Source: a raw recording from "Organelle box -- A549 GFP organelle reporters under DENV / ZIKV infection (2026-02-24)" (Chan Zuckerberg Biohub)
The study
Live A549 human lung adenocarcinoma cells, each well carrying one GFP-tagged organelle marker, were imaged in 3D every 6 h on a spinning-disk confocal, either uninfected or after adding dengue or Zika virus.

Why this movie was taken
It is one of 9 fields of dengue well C5 with the RAB11A marker; Zika (9 fields) and uninfected (17 fields, two wells) serve for comparison. It was not chosen for what it shows. Left: GFP-RAB11A, marking recycling endosomes, as a maximum projection that may not span the cells' whole depth. Right: label-free phase of the same field, one plane, reconstructed from brightfield. There are 4 frames, at 0, 6, 12 and 18 h after the first; filming began a few hours after virus was added, dose not given. Scale 0.352 µm per pixel. GFP is reduced in size, with gamma 0.7 and fixed contrast; the brightest parts can saturate. Bleaching, drift and focus are uncorrected. No channel reports which cells are infected, and cells can move, divide or detach unseen between frames. Fields of one well may overlap and are not independent replicates.

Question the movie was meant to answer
In a well given dengue virus, do the distribution and brightness of GFP-RAB11A, or the shape and number of cells, change over 18 h, and if so how?

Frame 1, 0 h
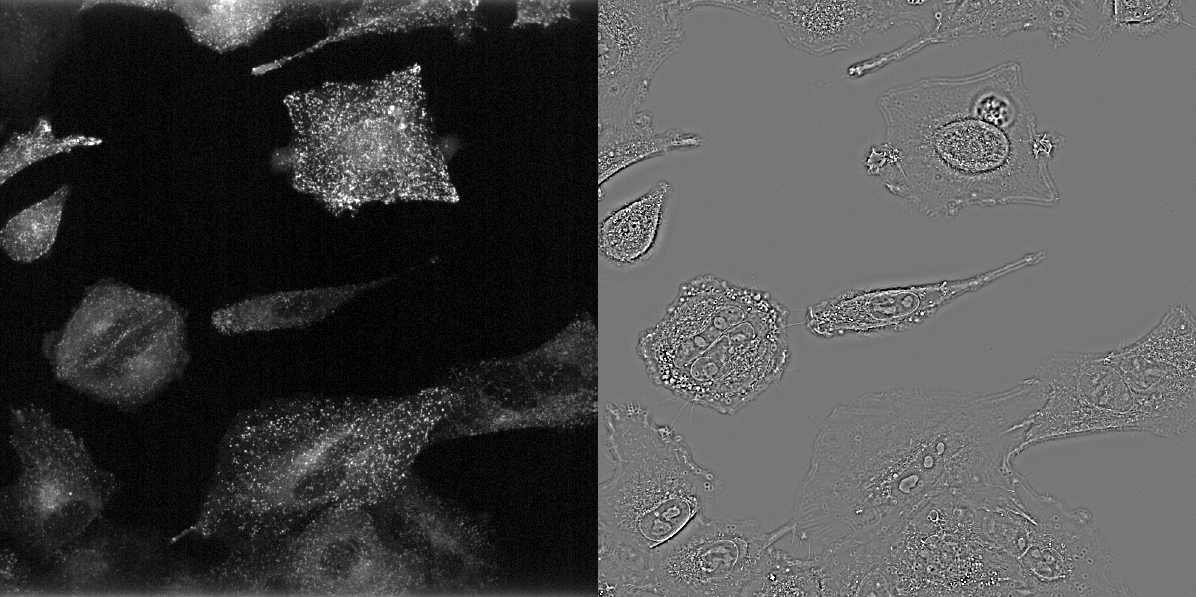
A549 cells constantly take in surface membrane and return part of it through recycling endosomes. RAB11A, a small GTPase, works on these carriers: in its GTP-bound form it recruits adaptors and motors that move receptors and integrins from a compartment near the centrosome to the plasma membrane. Dengue enters by endocytosis, replicates on ER membranes and leaves through the secretory pathway, so the experiment asks whether infection disturbs recycling or cell survival. Virus has been present for some hours, so this is an early exposed state, not an uninfected baseline, and infected cells cannot be identified.

The recycling system differs between cells. The angular, well-spread cell is packed throughout with RAB11A puncta; they are about as numerous over the cell body as at its edge, but individually brightest along the outer few micrometres and at some corners, as if carriers cluster there near the surface. The spindle-shaped cell is much dimmer, with signal concentrated at its blunt end, possibly its leading edge. A single cell near the compact pair has a juxtanuclear patch, consistent with a pericentriolar compartment. In the compact pair, RAB11A lines the border between two nuclei, perhaps recently divided sisters, and the pair's outer margin is already beaded. Unequal reporter expression probably explains much of the brightness range. Most cells are attached and spread; the granular bodies on the angular cell could be debris or dying neighbours.

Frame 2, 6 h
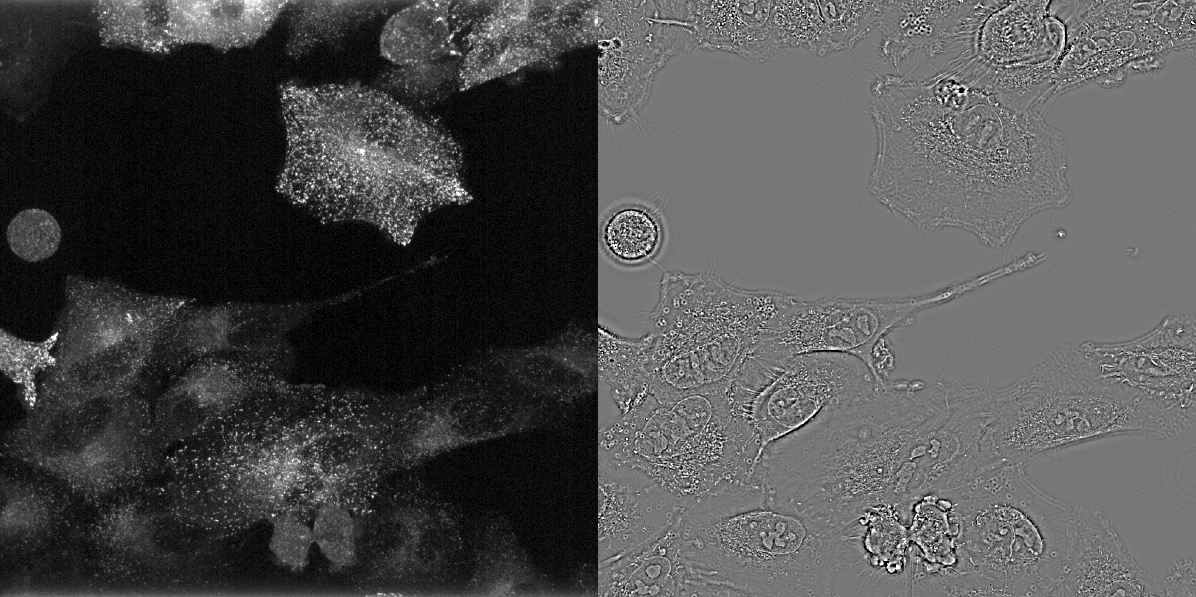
The cells are spreading, joining up and probably dividing, with no sign of widespread virus-induced damage; they now cover about two-thirds of the field, up from just over half. Lower cells that stood apart form a nearly continuous sheet. The spindle cell has broadened against its neighbours while its thin tail stays anchored, so its blunt end remains only a tentative leading edge. Six hours is too long to trace every cell, including the compact pair.

The angular cell has enlarged by about a fifth and spread a wide lamella to one side of its nucleus. RAB11A carriers still fill it and crowd its corners, but a bright juxtanuclear spot now stands out, probably the pericentriolar recycling compartment.

Two small, joined bodies with blebbing edges in the lower sheet look like daughters in late cytokinesis, though dying cells can also bleb. In other cells RAB11 and its effector FIP3 enter the furrow and midbody, and losing FIP3 impairs abscission (PMC3310825), but no midbody enrichment is evident here. A smooth sphere about 20 µm across sits where a tapered cell stood at 0 h, probably the same cell rounded up; its RAB11A is now diffuse, with no juxtanuclear spot, so it could be mitotic or detaching. Another cell in the upper sheet has also rounded up and trails retraction fibres.

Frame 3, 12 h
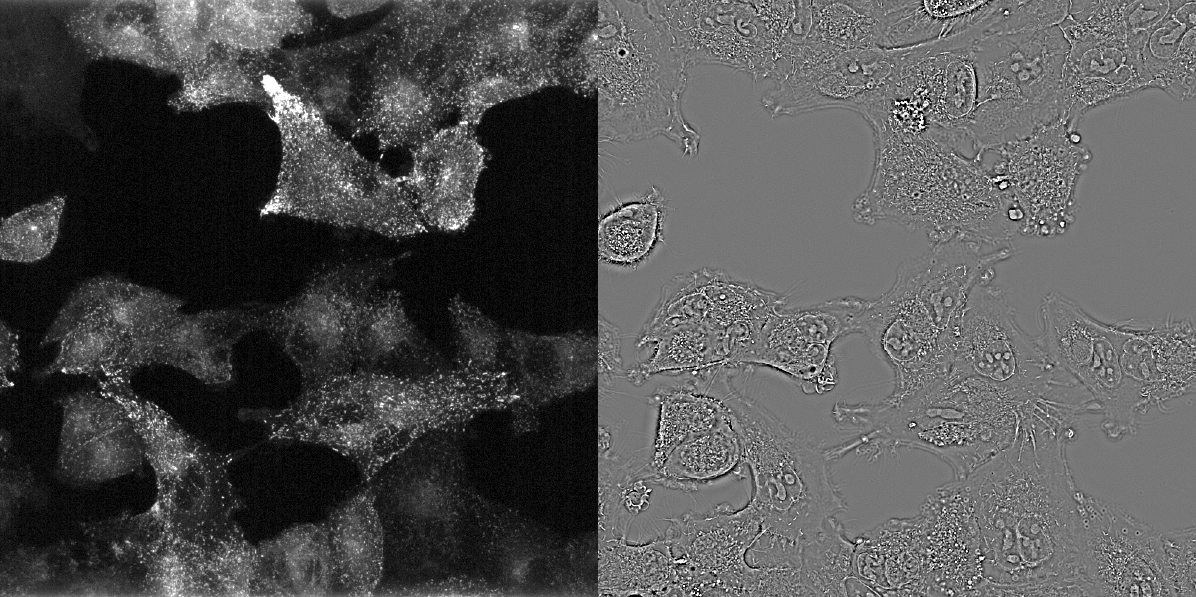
The angular cell has probably divided: two similarly bright RAB11A-rich cells now abut where one stood. Their combined area and total RAB11A signal are within about a tenth of that cell's at 6 h, as expected if its contents were shared, though the split is roughly two to one, uneven for sisters. Mitosis fell between frames and the phase plane does not resolve their nuclei, so a bright neighbour moving in remains possible. The smaller cell has a juxtanuclear RAB11A patch, again suggesting a pericentriolar compartment. In the larger one, carriers pack a narrow, drawn-out corner close to where the angular cell's corner lay at 6 h, perhaps held there by adhesion as the cell body shifts; the projection also makes thick regions look brighter.

The upper sheet has advanced to meet these cells, and total cell cover rises to about three-quarters of the field. On its left side the lower sheet has instead opened into gaps bridged by elongated cells, with RAB11A puncta along their margins and tips, so the joining-up at 6 h was temporary there. That fits ordinary migration and does not require infection. Beside one gap, a compact pair has a sharp RAB11A line along its shared border, resembling the 0 h pair and probably sisters.

The sphere's likely successor is a tapered, attached cell with puncta and a juxtanuclear spot, like the one there at 0 h, which argues against death. Only one cell is visible, so any sister lies out of view. Attached, granular cells occupy the blebbing pair's place, as expected if daughters respread. Neither widespread cell loss nor a shared RAB11A redistribution is evident.

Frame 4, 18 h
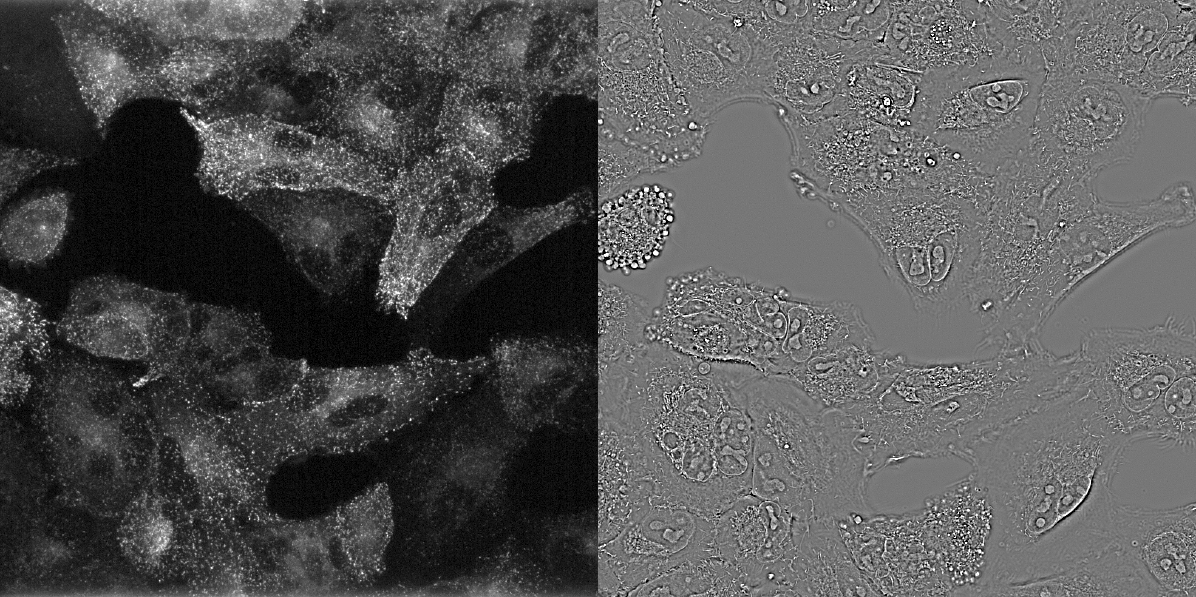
The cells keep migrating and spreading until they cover about 86% of the field, and the lower sheet has largely closed again, so its 12 h opening was temporary. The two RAB11A-rich cells, or their likely successors, have changed shape: one now stretches along the upper sheet, while the other extends a process into the open space, with carriers concentrated at its ragged tip. This would suit membrane and integrin delivery to a leading edge; in A549 cells, depleting the RAB11 effector RCP slows migration (PMC5739595). Carriers could also collect in a retracting end. The intense corner has gone and puncta are more even, probably because that corner retracted or released; thinner spreading or bleaching could add to the dimming.

The tapered cell has not become a sphere again. It has broadened and keeps its juxtanuclear RAB11A spot and its total signal, but its edge is now ringed with blebs. Contraction, stress or early injury could each do this, and its survival is not settled. Beaded margins on a few other cells resemble those of the pair at 0 h and of cells in an uninfected well, so they do not mark infection. Below the upper sheet, a dim triangular cell or tightly apposed pair shows two touching nuclei. Most cells remain attached, several with juxtanuclear RAB11A, and over 18 h no common redistribution or widespread loss appears.

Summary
RAB11A carriers return internalised membrane and receptors to the cell surface, and in these A549 cells they stay punctate while the cells move and change shape. At 0 h an isolated angular cell is filled with puncta, brightest at its margins and corners, whereas other cells show juxtanuclear patches or a weak signal. By 6 h that cell has spread and has a bright juxtanuclear spot. A joined, blebbing pair is probably finishing cytokinesis. By 12 h two RAB11A-rich cells lie near the angular cell's position; their combined area and signal nearly match the single cell's, which favours division, but their nuclei are not resolved. Carriers crowd a drawn-out corner there. The upper sheet advances to meet these cells, while part of the lower sheet opens at 12 h and largely closes by 18 h, when the bright carriers are more evenly spread, apart from a ragged process tip. Cell cover rises at every step, from about 54% to 86% of the field, through spreading, migration, probable division, or a mixture.

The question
The movie answers partly. Cell shape and RAB11A distribution do change, but differently from cell to cell, and no shared collapse or dispersal is evident: puncta per cell area stay nearly constant. Cover rises with no widespread loss; exact numbers cannot be read from overlapping cells. Two uninfected fields, one per well, behave alike: cover rises from about 65% to 93% and 99%, and they too show bright corners and tips and juxtanuclear patches; one also contains beaded cells. Typical RAB11A signal over cell area rises by about 6–12% in this and two other dengue fields, but falls by 5–12% in the uninfected fields and 15% in one Zika field. That small difference comes from single wells, and focus, bleaching and crowding could produce it. Without an infection marker, no change here can be assigned to dengue.

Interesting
1. One cell may round reversibly. A tapered cell at the edge of the field at 0 h is replaced by a sphere with diffuse RAB11A at 6 h, a similar tapered cell with a juxtanuclear spot at 12 h, and a broader, blebbing cell that keeps the spot at 18 h. This could be aborted mitosis, division with a sister out of view, contraction or exchange of cells. Confidence is low; image every 5–10 min with DNA and caspase reporters.

2. RAB11A crowds particular corners and tips, then leaves them (0, 12 and 18 h). Carriers may feed protrusions or collect in retracting ends. The same pattern in uninfected cells makes it ordinary motility rather than a sign of infection; its meaning is uncertain. Track carriers with a paxillin marker, then test RAB11A depletion or dominant-negative RAB11A.

3. The triangular cell below the upper sheet at 18 h contains two touching nuclei with one juxtanuclear RAB11A patch, as if cytokinesis had failed. Closely apposed sisters are the main alternative, since the pairs at 0 and 12 h have a RAB11A-lined border between them. Confidence is low to moderate. Use DNA and membrane labels in 3D, and compare frequencies across uninfected, dengue and Zika wells.

